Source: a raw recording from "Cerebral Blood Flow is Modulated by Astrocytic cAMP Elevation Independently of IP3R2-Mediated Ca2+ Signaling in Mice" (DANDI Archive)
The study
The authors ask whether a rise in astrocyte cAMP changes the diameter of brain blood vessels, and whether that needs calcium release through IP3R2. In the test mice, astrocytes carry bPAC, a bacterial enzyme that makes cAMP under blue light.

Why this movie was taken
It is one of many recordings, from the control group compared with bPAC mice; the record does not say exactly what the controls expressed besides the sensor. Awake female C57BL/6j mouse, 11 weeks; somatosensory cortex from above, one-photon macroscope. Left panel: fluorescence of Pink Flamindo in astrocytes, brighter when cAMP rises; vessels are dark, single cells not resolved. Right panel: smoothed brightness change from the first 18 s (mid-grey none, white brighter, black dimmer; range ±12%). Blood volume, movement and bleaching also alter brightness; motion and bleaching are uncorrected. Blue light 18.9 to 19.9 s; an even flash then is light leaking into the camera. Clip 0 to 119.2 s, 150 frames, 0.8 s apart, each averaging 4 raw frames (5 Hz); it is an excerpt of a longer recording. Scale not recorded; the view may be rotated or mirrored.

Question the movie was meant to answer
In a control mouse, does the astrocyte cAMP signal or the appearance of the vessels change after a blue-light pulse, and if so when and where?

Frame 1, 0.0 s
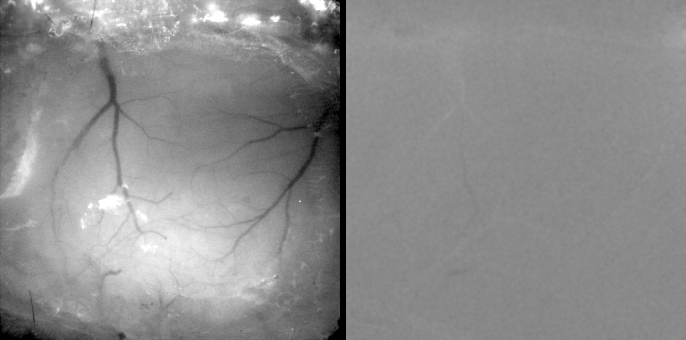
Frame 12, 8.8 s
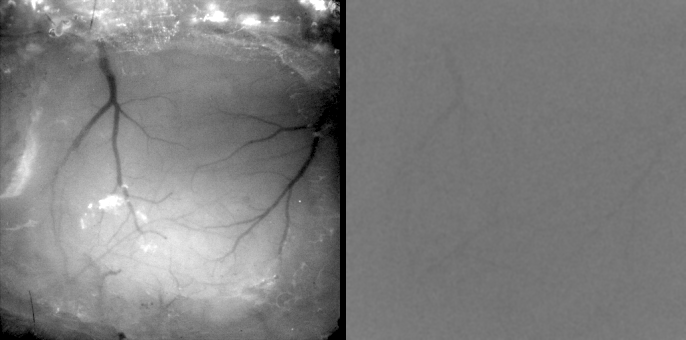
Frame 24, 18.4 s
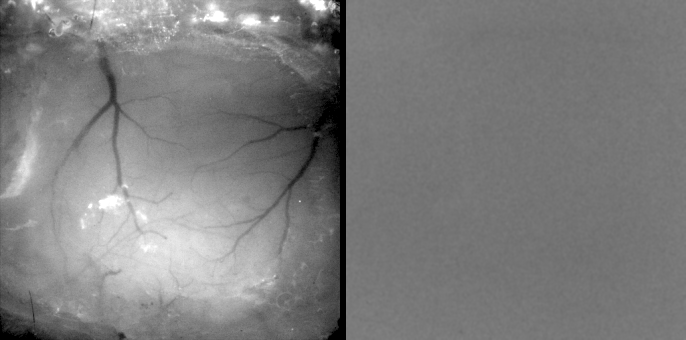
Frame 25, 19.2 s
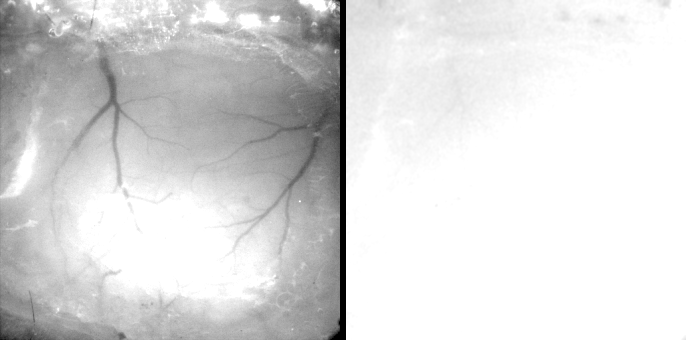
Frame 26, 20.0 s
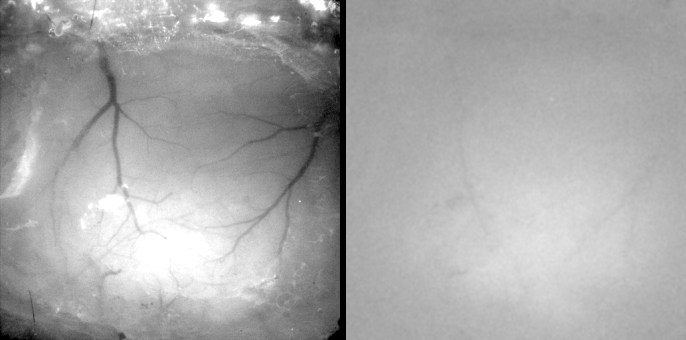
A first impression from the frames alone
The surface vessels may fall into two groups that change separately and sometimes in opposite directions. Seen in frames: the left central branch and the short vessel below it share a sign. Both are dark at 0.0 s, pale at 9.6 and 16.8 s, dark at 36.0 s, and pale at 57.6, 84.8 and 95.2 s. The fine vessels beyond the left tips often do something else. They are slightly pale while the central branch is dark at 0.0 and 6.4 s, absent or dark around 9.6 to 10.4 s while it is pale, and dark at 36.8 s while the left tree is faintly pale. At 3.2, 46.4 and 98.4 s the right tree and fine vessels are pale while the short vessel barely shows. A single field-wide cause does not predict this sorting. Established: arteries and veins differ in oxygenation, in volume changes and in timing. Inference: the groups may be arterial and venous. The main alternative is depth: axial brain movement would sharpen vessels on one side of focus and blur those on the other, giving opposite signs without any blood change.

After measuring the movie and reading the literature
Surface vessels split into early and delayed-opposite groups
In an awake mouse, and in two recordings of it, darkening of a faint branching surface vessel is followed about 1.6 seconds later by paling of a darker vessel, as expected if a small artery fills and better-oxygenated blood then reaches a vein, though artery and vein were not independently identified.

What could not be tested comes first: there is no second wavelength, flow direction or behavioural record, so artery, vein and oxygenation are inferences. Depth was not measured, and the raw 5 Hz frames were not available, so aliased breathing or heartbeat is not excluded.

Blood absorbs light, so a vessel over fluorescent tissue darkens with more blood or more deoxygenated blood. The first reader saw two groups of vessels changing separately. Tracing 17 segments confirms the core of this. The short vessel and distal central branch move together (r=0.86), the faint oblique vessels move together (0.82-0.93), and short vs oblique is -0.12. The left panel gives the same grouping, so the smoothed display did not create it. The right tree was misplaced: with the left trunk it lies between the extremes. Signs are often, not always, opposite: 34 against 27 counted frames here, 24 against 10 in the same mouse's second recording.

The groups are linked by a delay. When the oblique vessels darken, tissue dims about 0.8 s later and the short vessel pales about 1.6 s later. With each trace's own rhythm removed, this stands at -0.49 and -0.44 in two of two awake recordings of this mouse (limit 0.26). Oblique activity predicts the short vessel and not the reverse, so a vein-first account is unlikely. Beyond this mouse the evidence is weaker. One other control shows the delayed term (-0.26 to -0.35 for two of three dark vessels, -0.23 and -0.24 for the third), though its vessels mostly move together; another is borderline (-0.24); the bPAC mouse shows a 0.8 s delay with the same sign. Under anaesthesia there is too little fluctuation to test.

Focus change fits poorly. Simulated blur matched to the peak loss removes 0.4-3% of integrated darkness in core and right-tree vessels; 11-16% was lost. Movement seen in the top strip explains 1% of core, 10% of oblique and 24% of right-tree variance.

The best account is ordinary physiology: a small artery fills, tissue blood volume rises, and better-oxygenated blood then lightens the vein; passive venous emptying is the main rival. The oblique system branches, crosses the central branch and is about half as dark as equally narrow tree branches. The nearest opened paper, PMC11931294, also separates vessel classes in awake mice, but reports veins leading at locomotion. The source paper could not be found.

The opposition is present before the light pulse. The practical message is a caution: vessel brightness in a single-colour sensor movie mixes blood volume and probably oxygenation, and should not be read directly as diameter or cAMP.

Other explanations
1. Axial movement or depth (0.05). Core and right-tree vessels lose 11-15% of peak and 11-16% of integrated darkness when pale; blur with the same peak loss would remove 0.4-3% of area (5% in the trunk). Oblique vessels lose 24-32% of peak and 18-46% of area. A one-way 1.6 s delay is not expected from focus. The strip at the top, the only mainly nonvascular region, explains 1% of core, 10% of oblique and 24% of right-tree variance; after removing it short vs oblique is -0.05 to -0.13. The larger regression in a check used regions holding these vessels and is not relied on. The 24% leaves some movement or shared haemodynamics in the right tree. Depth itself was not measured.
2. Lateral motion (0.02). Shift SD at most 0.064 px; single-signed profiles. The speck region shows a vertical-shift correlation (-0.3 to -0.7), but it contains the vessels.
3. Vein first, from movement, breathing or pressure (0.1). Prewhitened and one-way tests go against it in both recordings of this mouse; core to oblique in the main movie is just at its limit (F 2.26, limit 2.25), so a minor contribution remains possible.
4. Passive venous emptying or compression after arterial filling rather than oxygenation (0.25). Not separable with one wavelength.
5. One field-wide cause differing only in amplitude (0.03). Against it: near-zero same-time correlation of two internally consistent signals, twice.
6. Astrocyte cAMP (0.02). Vessel-shaped and present before the light.

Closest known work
Nearest, passages read: PMC11931294, awake mouse somatosensory cortex, thinned window, spectroscopic imaging. PCA separates vessel types; locomotion causes an early haemoglobin fall in large draining and meningeal veins before the rise in pial artery and vein. Same: vessel classes differ in time and sign. Differs: total haemoglobin, several wavelengths, aligned to running, vein leads. Left as new here: a spontaneous, artery-like-first, vein-like-opposite sequence at 1.6 s in a single red cAMP-sensor channel.
PMC12119086 (passages read): blood volume and oxygenation change apparent fluorescence in behaving mice; no artery/vein split in those passages.
PMC4922613 (passages read): local and global haemodynamics in awake mice; fitted weights differ strongly between vessels and nearby pixels, left open.
PMC8270975 (abstract opening only): timing of vascular events along arbors.
PMC5544736 (abstract only): Pink Flamindo spectra.

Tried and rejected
Right tree joined to fine vessels: rejected. Defocus: rejected by the area test with simulated blur as control. Ambiguity of order from the 0.3 Hz rhythm: resolved for this mouse by prewhitening. Regression on regions containing vessels: replaced by the top strip alone. Static darkness as artery/vein label in other mice: unreliable in 236. First paths for two vessels in 326 missed them; redrawn ones had little signal. Comparing oblique with the wider short vessel for darkness: replaced by equally narrow branches. Diameter: widths unchanged within the 0.5 px step for most segments, so no diameter claim. Raw-data processing: the grouping is in both panels, so smoothing and baseline division did not make it; saturation in these profiles is at most 1.2%. Averaging 4 frames and 5 Hz sampling could alias breathing or heartbeat and set the 0.8 s step; not testable here. Excerpting: both halves of the post-light record agree in the main movie, but the rest of the recording was not available.

